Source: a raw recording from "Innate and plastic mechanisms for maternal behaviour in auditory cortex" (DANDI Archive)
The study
The authors image calcium in excitatory or inhibitory neurons of the auditory cortex of female mice while playing pure tones, recorded pup distress calls, or calls morphed to be faster or slower. They ask how much of the cortex's sensitivity to pup calls is innate, and how experience with pups and oxytocin shape it.

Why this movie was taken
It is one of many recordings made to compare responses across mice, call types and stages of co-housing. This C57BL/6 virgin female was co-housed with a mother and litter, tested for retrieval every 12 hours, and imaged in vivo when she had just begun to retrieve pups. Pup calls with altered intervals between syllables were played; the file records no sound times. Two-photon imaging shows a calcium indicator (type not recorded) in inhibitory neurons; a cell brightens as calcium rises with firing. Single grey panel, 230 frames about 0.26 s apart, 58.6 s, excerpted from raw frames 68-301 of 820. A running mean of 5 frames (1.3 s) and slight smoothing blur fast changes; fine flicker is photon noise. Contrast is fixed; motion and bleaching are uncorrected. Scale and depth are not recorded; orientation may be rotated or mirrored.

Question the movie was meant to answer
Do inhibitory neurons in this field change their calcium signal while tempo-morphed pup calls are played, and if so which cells, when and how strongly?

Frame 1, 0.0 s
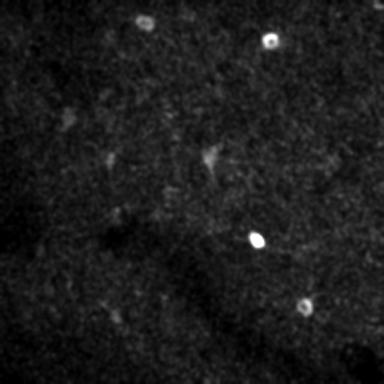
Sparse inhibitory interneurons lie within the auditory cortex of an awake-or-anaesthetised (state not given) virgin female that has just begun retrieving pups. In auditory cortex generally, thalamic and local excitatory inputs drive these GABA-releasing cells, which then restrain neighbouring pyramidal cells and sharpen the timing of their sound responses. Spikes open voltage-gated calcium channels, so the indicator brightens quickly and fades over a second or so. Altering the intervals between pup-call syllables tests whether this inhibition follows call tempo, which co-housing and oxytocin may tune.

At the start, only a handful of somata stand out from dim neuropil, as expected when a minority class carries the indicator. Three cells show bright cytoplasm around a darker nucleus, the usual look of a healthy cell whose indicator stays out of the nucleus. A compact neuron between them is uniformly saturated: it may be firing strongly, or its indicator may have filled the nucleus through overexpression, and saturation would hide further rises. A fainter, tapering soma with a process near the field's centre, and several dimmer ones, are probably quieter, weakly labelled or out of focus. The dark oblique band is probably a blood vessel's shadow. One frame gives baseline brightness, not a response.

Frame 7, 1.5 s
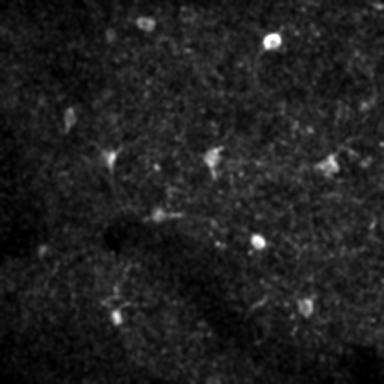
The cortex has most likely shifted slightly in depth under the objective, so the imaging plane now cuts these interneurons at a different level; a synchronous burst of firing explains the pattern less well. Several somata brighten together, including two branched cells level with the central tapering neuron and one below the vessel shadow. A bipolar cell with a lateral process emerges at the shadow's edge, where almost no soma was visible before. Fine dendrites and puncta also come into view, while the saturated neuron dims and rounds and the lowest ring-shaped cell loses its clear nuclear hole. Calcium entry would brighten a cell in place, but would not re-section its neighbours.

Brain movement from breathing, posture or locomotion is a probable cause. The smooth build-up may be an abrupt shift spread out by the running mean. Sound-evoked calcium could still contribute in the branched cells, but cannot be separated here. The cells I called dim were probably mostly out of focus rather than quiet.

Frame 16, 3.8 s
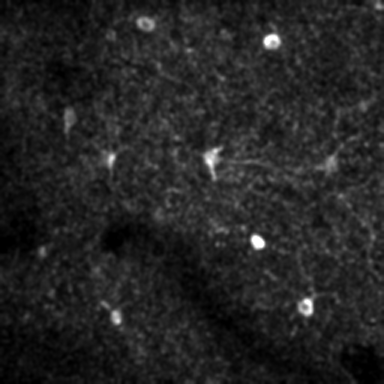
Shared synaptic drive is probably reaching several interneurons at once. From about 2.6 s the neuropil begins to brighten, and over the next second the compact neuron, the lowest ring-shaped cell and the central neuron all rise with it. The compact neuron, which had dimmed until about 2.5 s, roughly doubles and saturates by 3.3 s; the lowest cell nearly doubles around its nuclear hole. The labelled neurites belong to inhibitory cells, so brighter neuropil would mean calcium entering interneuron dendrites and axons, not only somata. A long dendrite becomes visible beside the central neuron, probably because it is filling with calcium or has entered the plane; it has not grown.

Other cells move the opposite way: the branched cells on either side, the cell below the vessel shadow and the bipolar cell fade over the same second or so. They could be clearing calcium from the earlier rise or receiving inhibition. A return from the earlier shift in depth could also produce mixed gains and losses, but the tissue hardly moves sideways now, so depth alone is a weaker explanation. One such event cannot show whether a call drove it.

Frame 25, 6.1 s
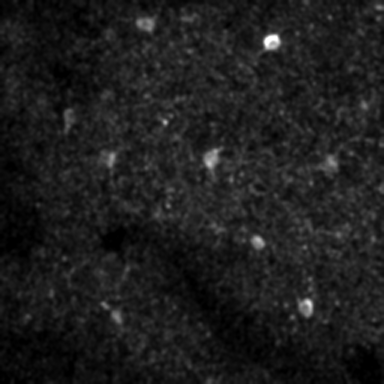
The neuropil probably completes a transient of calcium in interneuron dendrites and axons. It peaks at about 4.6 s, roughly a third brighter than before the rise, and is back near its starting level by 6.1 s. Fine dendrites near the right-hand branched cell and the central neuron are clearest at the peak and fade with it, while the vessel shadow and the ring-shaped cells keep their places. A rise and fall over about 3 s fits a brief volley of synaptic input followed by calcium clearance. Thin neurites also change brightness easily with small axial shifts, so movement can still contribute.

The compact neuron, lowest cell and central neuron peak between about 4 and 5 s and then decline, so they probably share part of this drive.

The top right-hand ring cell does the reverse. It loses about a third of its signal by 5.1 s and largely recovers by 6.1 s, partly hidden because its rim is saturated. It may be inhibited while its neighbours are driven.

A small bright punctum up and left of the central neuron by 5.4 s is perhaps a piece of neurite.

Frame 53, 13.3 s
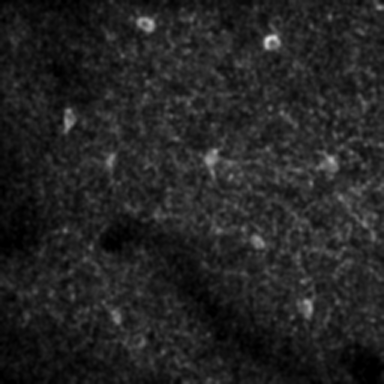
The compact neuron probably fires a burst of spikes. It brightens to near saturation at about 8.4-9.0 s with its outline little changed and fades by about 10.8 s. The neuropil stays low and the other ring-shaped cells keep their outlines, so it acts without the shared rise seen earlier. The central neuron is dimmer then, so a small depth shift could still contribute.

From about 12.8 s the neuropil starts to rise again, about 10 s after its first rise began. The long oblique dendrite below the right-hand branched cell, faint at 12.0 s, becomes distinct with it, while the tissue does not move sideways. Renewed synaptic drive onto interneuron dendrites and axons probably explains this; a small axial shift could add to it.

The top right-hand ring cell again moves the opposite way. It stays bright until about 12 s and then falls steeply, in place and around a clearer nuclear hole. Probably its firing drops as other interneurons are driven. Less out-of-focus light from a dimmer cell would also clear the hole, so the hole alone does not show a change of plane. The compact neuron does not join this second rise.

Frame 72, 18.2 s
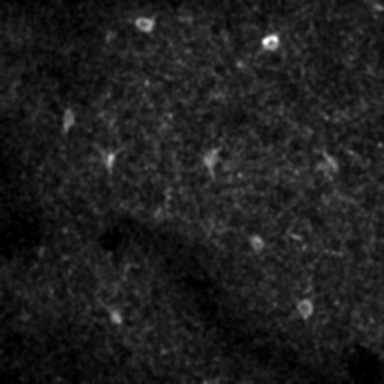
The neuropil probably carries a second, longer calcium transient. It is strongest at about 14.1 s, stays high to about 16 s and declines by 18.2 s, and the long oblique dendrite follows the same course. The vessel shadow, the dark gaps and the ring-shaped somata hold their positions, and several neurites that brightened in the first transient brighten again. That favours repeated drive to the same interneuron processes. The match between the two is only partial, so some change of depth may be included. The left-hand tapering cell nearly disappears at 14.8 s and re-emerges as neuropil falls; it may lose calcium, or a small axial shift may take it out of focus.

The top right-hand ring cell is lowest at about 15 s, at less than half its earlier signal, then climbs back to near saturation by about 18.4 s as the neuropil declines. This recovery looks more like release from suppression than a separate burst, and its ring shape survives throughout.

By 18.2 s the compact neuron shows a dim centre inside a brighter rim. Its nucleus therefore probably excludes the indicator, which weakens my earlier suggestion of nuclear filling through overexpression.

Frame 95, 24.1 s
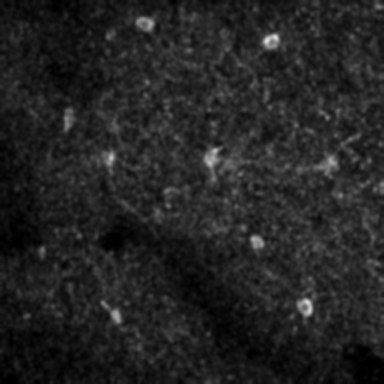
The cell below the vessel shadow and the small body to its upper left brighten together, probably through shared drive. Both climb from about 20.7 s, peak at 22 s and fade over the next 1-2 s, and a cell at the tissue's lower edge peaks at 21.8 s too. The two also rose together in the first 3 s. The tissue steps slightly sideways between 20 and 21 s, however, just before the rise, so movement may have re-sectioned these cells, or may have accompanied an arousal signal that excited them. The compact neuron also rises briefly at 21.0 s.

From about 23 s the neuropil starts its third clear rise, again about 10 s after the last one began, and is about a third brighter by 24.1 s. The regular interval suggests that it follows the repeated playback of calls, though no sound times are available to confirm it.

The top right-hand ring cell dims to 21.8 s, flares at 23.0 s and falls again as neuropil rises. Its first dip comes with only a small neuropil rise and with the sideways step, so it is not suppressed only on the 10 s rhythm. Lateral dendrites of the right-hand branched cell appear with the neuropil rise.

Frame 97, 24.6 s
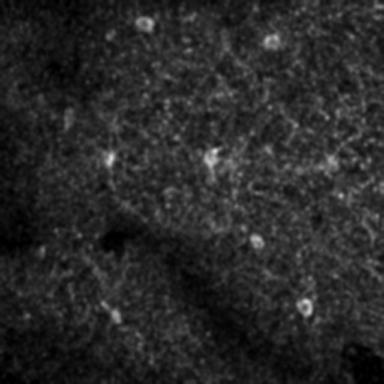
The top right-hand ring cell is probably being silenced as the surrounding inhibitory neuropil is driven. It drops from bright to moderate within half a second while neuropil climbs steeply, and its place and nuclear hole hold. The same opposition occurred during both earlier neuropil rises, so a shared cause is more likely than chance clearance after a flare. Inhibitory neurons contact one another, and a fall in spiking would let pumps and exchangers remove calcium. The running mean hides the true rate and the order of the two changes.

Some of this may still be movement. The bent dendrite between the right-hand branched cell and the central neuron sharpens, and that branched cell's soma fades among brighter neurites. The tissue shows almost no sideways shift, and the top left-hand and lowest ring cells barely change, so any axial shift is probably small. The central neuron gains with the neuropil and may share the excitatory drive, while the compact neuron hardly changes. The cell below the vessel shadow dims only slightly further.

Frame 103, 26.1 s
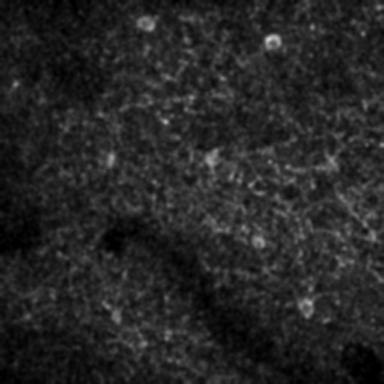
The neuropil reaches its third peak, probably because calcium has built up in the dendrites and axons of many interneurons. It is almost half as bright again as before the rise at about 25 s and is just beginning to fall at 26.1 s. The long oblique dendrite below the right-hand branched cell and a beaded dendrite running from that cell toward the central neuron are visible again, in the positions they held near 14 s. Neurites curve around dark, rounded gaps, some of which are probably unlabelled cell bodies. The repeat of one pattern about 10 s after the last favours a recurring drive, probably the call playback. A sound-evoked movement that brings the same neurites into focus each time would look similar: in other work sounds evoke small body movements that repeat from trial to trial (PMC9905016).

The top right-hand ring cell is lowest at about 25.3-25.6 s and starts to recover by 26.1 s around a clear nuclear hole. The left-hand tapering cell also nearly disappears near the neuropil peak.

The cell below the vessel shadow keeps fading, through calcium clearance, depth change or both.

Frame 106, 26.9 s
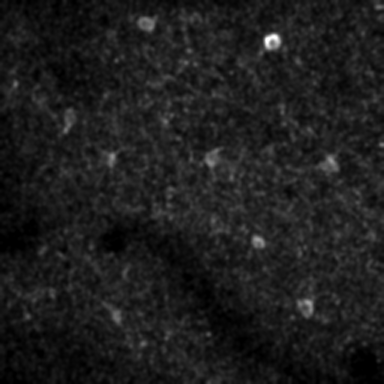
The top right-hand ring cell probably resumes firing as the neuropil transient ends. Between 26.1 and 26.9 s it almost doubles and reaches saturation, while neuropil falls most of the way to its resting level. It recovered in the same phase after the first two transients, so the likeliest reading is release from suppression: its inhibitory inputs quieten, or its excitation returns. The cell stays in place, and its nuclear hole narrows as its rim saturates, which is expected in a brighter cell and need not mean a new plane.

The long oblique dendrite and the beaded dendrite fade with the neuropil, as expected if their calcium is being cleared. At the same time the right-hand branched cell regains a broad soma, the left-hand tapering cell emerges and the central neuron's tapering process reappears. Part of this may come from less surrounding glare and part from a small return in depth, which the images cannot separate.

The compact neuron brightens only slightly, so it does not follow this cycle.

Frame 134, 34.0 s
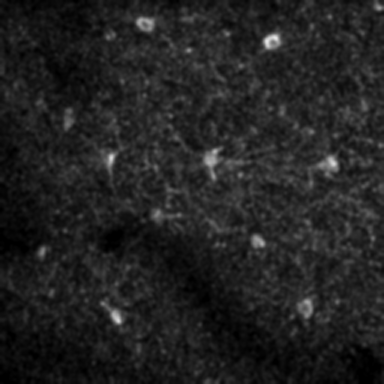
The top right-hand ring cell probably fires steadily between two neuropil transients. It remains near saturation from 26.9 to 30.5 s and is still fairly bright at 32.8 s while neuropil stays low. By 34.0 s it dims around a wider nuclear hole.

That dimming comes as neuropil starts to rise again from about 33.3 s, once more about 10 s after the previous rise began. Fine dendrites come into view and the central and branched neurons brighten, so these cells and processes may share the new drive.

The bipolar cell at the vessel shadow, both branched cells, the cell below the shadow and the small body to its upper left brighten together at about 30 s and again at 34.0 s. They rose together in the first seconds as well. These cells may belong to one co-driven group, or may lie where a small axial shift affects them alike; the sideways position hardly changes. The repeated shared gain weakens the case for a separate burst in the cell below the shadow at 22.0 s.

The compact neuron has a modest rise of its own at about 32.5 s and then fades.

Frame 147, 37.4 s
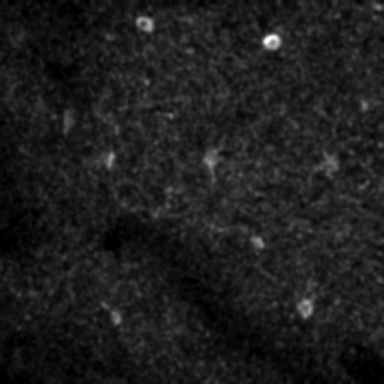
The top right-hand ring cell probably passes through another suppression and release. It falls by about 40%, to a minimum near 35.6-35.8 s, while neuropil is high, then climbs to near saturation by 37.4 s as neuropil declines. Its place and nuclear hole hold, and the top left-hand ring cell changes little. This is the fourth such dip during a neuropil rise, which makes a recurring event, probably the call, the most likely trigger.

The neuropil transient peaks at about 34.6 s and lasts roughly 3 s. The long oblique dendrite and the central neuron's lateral dendrites fade as it ends, as expected when calcium is cleared from neurites. The bipolar cell at the vessel shadow and the cell below it also dim, and the right-hand branched soma shrinks to a branch point, so an axial shift may be mixed in.

Arousal or a small body movement after each call could drive or suppress some interneurons and also shift the brain. Behaviour is not recorded here, so direct auditory inhibition and a movement-related effect cannot be told apart.

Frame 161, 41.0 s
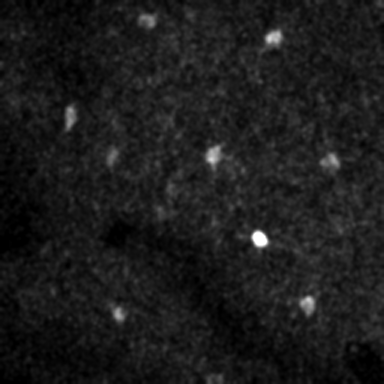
The compact neuron probably fires a strong burst here, during brain movement. It rises slowly from about 39.5 s, then more than doubles between 40.2 and 40.7 s and saturates. The right-hand branched and lowest cells change much less, so a calcium rise explains its large gain better than depth alone. It may still be sectioned nearer its middle, since it also looks larger, and saturation hides its true peak. The neuropil stays low, so this is not the shared transient seen earlier.

The cortex clearly moves. From about 40.2 s the somata shift together sideways, by nearly a sixth of a soma's width by 41.0 s, the three ring cells lose their clear nuclear holes, and fine neurites disappear. This sideways displacement is far larger than any during the neuropil rises. The central neuron becomes compact and bright, and a faint soma shows at the tissue's lower edge. Movement-related arousal could excite the compact cell, but behaviour is not recorded.

The top right-hand ring cell stays near saturation until about 39.7 s, with a thin process visible from 37.9 s, then dims as its outline changes. Calcium clearance, re-sectioning or both could explain that fall.

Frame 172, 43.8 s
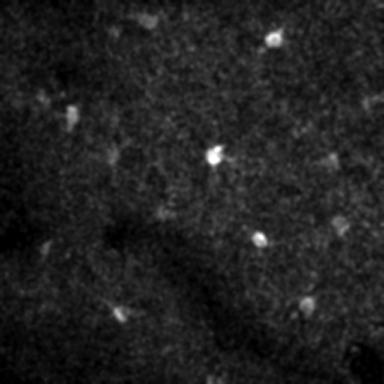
The compact neuron probably sustains its burst for about 2 s and then begins clearing calcium. It is saturated from 40.7 s, declines slowly until about 43.0 s, then faster, and by 43.8 s has lost about 40% of its visible peak while still bright. Saturation hides when the decline began, and the lowest cell dims over the same last half-second, so re-sectioning probably contributes.

The central neuron is a weaker candidate for firing. It climbs from 41.5 s to saturation and is still near its maximum at 43.8 s, when the compact neuron is falling, so the two are not in step. Its outline changes too: a lateral process shows from 42.5 s and a stubby projection sharpens by 43.8 s.

The cortex stays displaced throughout, sideways and probably in depth. A ring-shaped soma emerges between the right-hand branched and lowest cells from 42.7 s, the top left-hand ring cell blurs, and the cell below the shadow nearly vanishes at 42.5 s, then returns with processes. That the central neuron is bright only in this displaced state makes re-sectioning a strong alternative for it.

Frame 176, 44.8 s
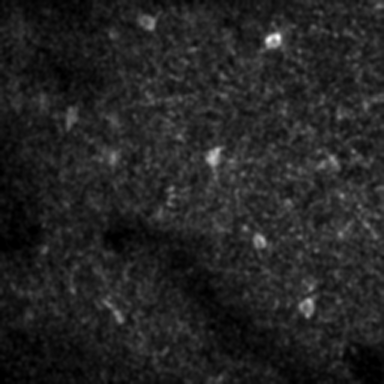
The cortex is sliding back toward its earlier position while a new neuropil transient begins. Most of the sideways offset is lost between 43.8 and 44.8 s. All three ring cells regain clearer nuclear holes, the cell below the vessel shadow narrows to a thin body with a process, and the soma that emerged at 42.7 s fades from 44.0 s. These changes are probably re-sectioning.

The neuropil also brightens, and a long, straight neurite appears up and left of the central neuron. This rise began at about 43.5 s, close to 10 s after the previous one, so the recurring drive probably contributes as well as the movement.

The compact neuron is probably clearing calcium. It dims steadily around a visible nucleus to about half its 43.8 s level, and even its cytoplasmic rim weakens.

The central neuron falls from saturation to moderate, mostly between 44.0 and 44.3 s, as a lower process appears and the tissue returns. That coincidence weakens its case for firing, though calcium decay could contribute.

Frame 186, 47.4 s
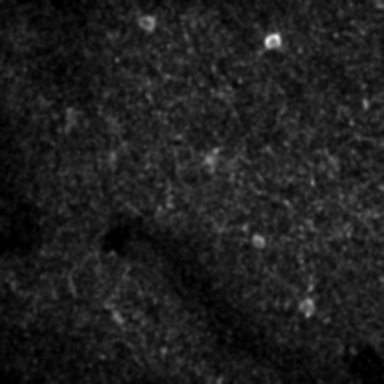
The neuropil probably completes its fifth calcium transient. It peaks at about 45.6 s and falls by 47.4 s, with the long straight neurite up and left of the central neuron and a hooked dendrite below the right-hand branched cell following the same course. Sideways movement is almost over by then, so recurring synaptic drive explains this part better than the brain movement before it. The tissue has settled slightly off its earlier position, however, which may be why some of these neurites differ from those in earlier transients.

The top right-hand ring cell dims by about a quarter to its minimum at 45.6-46.1 s, around a wider nuclear hole, then begins to recover. It repeats the opposition seen in earlier rises, but more weakly, perhaps because it was already below its maximum after the movement.

The left-hand tapering cell also falls to a faint patch by 46 s, and the central neuron and right-hand branched soma fade. Lower calcium, a small depth difference or both could explain this. The compact neuron stays at a moderate level, with no sign of a new burst.

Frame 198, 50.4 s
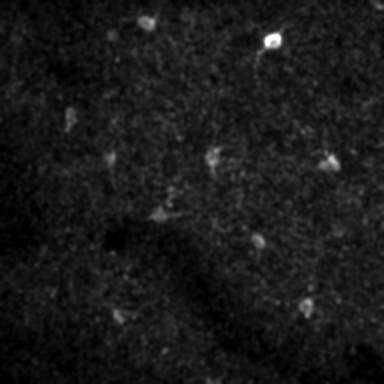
The interneurons return to a between-transient state, and the top right-hand ring cell probably regains steady firing. It climbs from about 47 s to saturation by 48.4 s as neuropil falls to its resting level, and it stays saturated, with a narrower nuclear hole and a thin process in view. Recovery in this phase has followed every earlier transient, so release from suppression is the simplest explanation.

The right-hand branched cell rises about fourfold from 47.6 s to a peak near 50 s. The bipolar cell at the vessel shadow rises with it and is clearest at 49.4-49.9 s, with its lateral process. The tissue shows no sideways movement over these seconds. The two have brightened together before, so they may share drive, but the bipolar cell's appearance from almost nothing also fits a slow axial drift, and darker neuropil makes faint somata easier to see.

The central neuron regains a rounded soma with a lower process. The compact neuron shows no new burst, so the cells are not synchronous.

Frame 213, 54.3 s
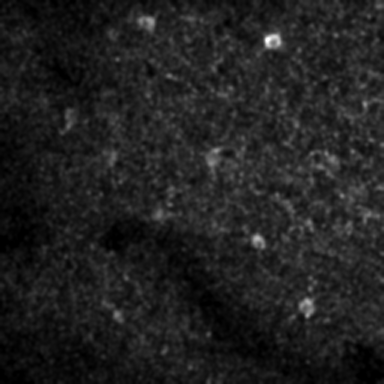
The right-hand branched cell probably clears calcium before the next shared event begins. Its soma fades by about 60% from 50.4 to 53.2 s, while the bipolar cell at the vessel shadow, the central neuron and the lowest ring cell largely hold their outlines and the tissue does not move sideways. That supports a calcium contribution to its gain near 50 s, although loss of its side lobe leaves slow axial drift possible.

From about 53.8 s the neuropil rises for the sixth time, again about 10 s after the previous rise began. By 54.3 s it is about a third brighter, mostly on the right-hand branched cell's side, and a curved dendrite between that cell and the compact neuron shows. Such regular spacing is hard to explain by random brain movement; call-driven input to interneuron dendrites and axons is more likely, with sound-evoked movement as an alternative.

The top right-hand ring cell is saturated until about 53.5 s and then falls steeply in place, around a wider nuclear hole, while neuropil rises. It is probably suppressed again. The bipolar and left-hand tapering cells also fade, while the compact neuron brightens only slightly.

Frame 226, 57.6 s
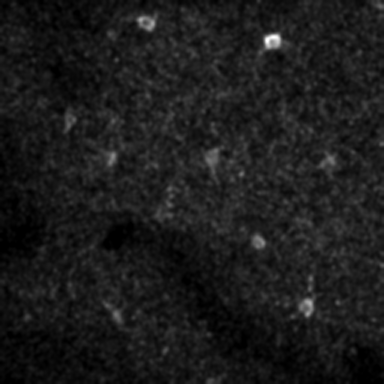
The neuropil peaks and then declines in its sixth transient, probably as calcium builds up in interneuron neurites and is cleared. It is about half as bright again as before the rise at 54.8-55.8 s and falls from about 56.6 s. The vessel shadow and the ring cells stay in place, which favours activity over a large shift. The right-hand branched soma shrinks to a branch point with a thin ascending dendrite, however, and both left-hand cells nearly vanish at about 55.8 s before returning, so a small axial movement may be included.

The top right-hand ring cell falls to less than half its earlier signal by 55.3-56.3 s and climbs back to near saturation by 57.6 s. This dip and recovery has now accompanied all six neuropil rises. The ring shape persists each time, so suppression of its firing during a recurring event is more likely than re-sectioning. A soma is also less sensitive to a few microns of axial movement than a thin process (PMC7318612).

The compact neuron shows no new burst.

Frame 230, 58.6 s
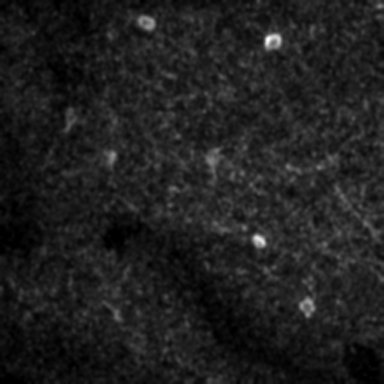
The compact neuron probably fires another burst. From 57.6 to 58.6 s it rises by about three-quarters to near saturation, its dim centre filling in, while the tissue hardly moves sideways. During the main neuropil transients near 14 and 25 s this cell did not brighten, so neither shared drive nor the appearance of dendrites explains the rise well. A slightly more oval outline still allows some re-sectioning, and the movie ends before any decay could test a calcium transient.

The neuropil makes a smaller rise at the same time, only about 4-5 s after the last large one began, so it does not fit the 10 s rhythm. The long oblique dendrite sharpens and the right-hand branched soma thins to a branch point with a beaded dendrite. A small axial shift or a spontaneous volley of input could cause this.

The top right-hand ring cell dips only slightly from near saturation, with a slightly wider nuclear hole. It again moves opposite to the neuropil, but weakly, as expected for a smaller event.

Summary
Auditory cortical interneurons release GABA to restrain and time their neighbours' sound responses. Spiking and synaptic input let calcium in, so an active cell's indicator brightens, then fades as calcium is cleared. Here the main event is a recurring one. The neuropil, made of interneuron dendrites and axons, brightens by about a third to a half six times, peaking at 4.6, 14.1, 25.1, 34.6, 45.6 and 55.3 s. The rises begin close to a 10.2 s cycle, and most last 2-3 s. The top right-hand ring cell does the opposite: its signal falls by about a quarter to nearly 60% during each rise and then recovers, keeping its ring shape. The tissue shifts sideways very little in five of the six. Suppression of this cell while other interneuron processes are driven is therefore the likeliest reading. The compact neuron follows its own course, with probable bursts near 8.4-9 s, 40.7-43 s and 58.6 s, and one rise at 3.3-4.6 s that coincides with the first neuropil transient. Clear sideways brain movement occurs at about 40.2-45 s, with smaller steps in the first second and at 20-21 s. Some depth change probably occurs at other times too, because several somata change outline.

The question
Partly, and probably yes. Neuropil rises and the top right-hand ring cell falls on a regular 10.2 s cycle, which fits repeated call playback. A second recording from this mouse at the same stage, and one from another mouse at that stage, show neuropil rises on the same cycle, counted from the start of recording; two further mice do not show it clearly. No sound times are stored, so call driving is inferred. A sound-evoked body movement that shifts the brain slightly in depth remains an alternative, especially for thin neurites, whose brightness is more sensitive to axial movement than that of somata (PMC7318612). The compact neuron's bursts do not keep to the cycle. Gains in the branched cells, the bipolar cell, the central neuron and the cell below the vessel shadow are not consistently tied to it, and depth could explain many of them. Saturation hides peak size, and the running mean hides onsets. Without the identity of each call or an unaltered-call comparison, tempo tuning cannot be judged.

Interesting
1. The top right-hand ring cell dips in all six neuropil rises and rebounds afterwards. It may be inhibited by other interneurons that the calls excite, as in a disinhibitory circuit. Confidence is moderate for the repeated dip, low for the circuit; sound-aligned imaging with a calcium-independent red marker, then staining for parvalbumin, somatostatin and VIP, would test this.

2. The recurring neuropil rise could be auditory or could follow movement: in mouse visual cortex, much sound-evoked activity was explained by small, stereotyped body movements (PMC9905016). Confidence that it recurs is high, that it is purely auditory low; recording whisking, pupil and locomotion with depth-corrected imaging, with and without calls, would separate these.

3. The cell below the vessel shadow and the small body to its upper left rise and fall together (correlation about 0.86), often with the left-hand branched cell, at about 2, 22, 30 and 34 s. Shared drive or shared sensitivity to depth could explain this. The soma at the vessel's edge looks bipolar, a shape reported for VIP neurons in auditory cortex (PMC4460767), and may be disinhibitory. Confidence is low; a z-stack and VIP staining would test both.

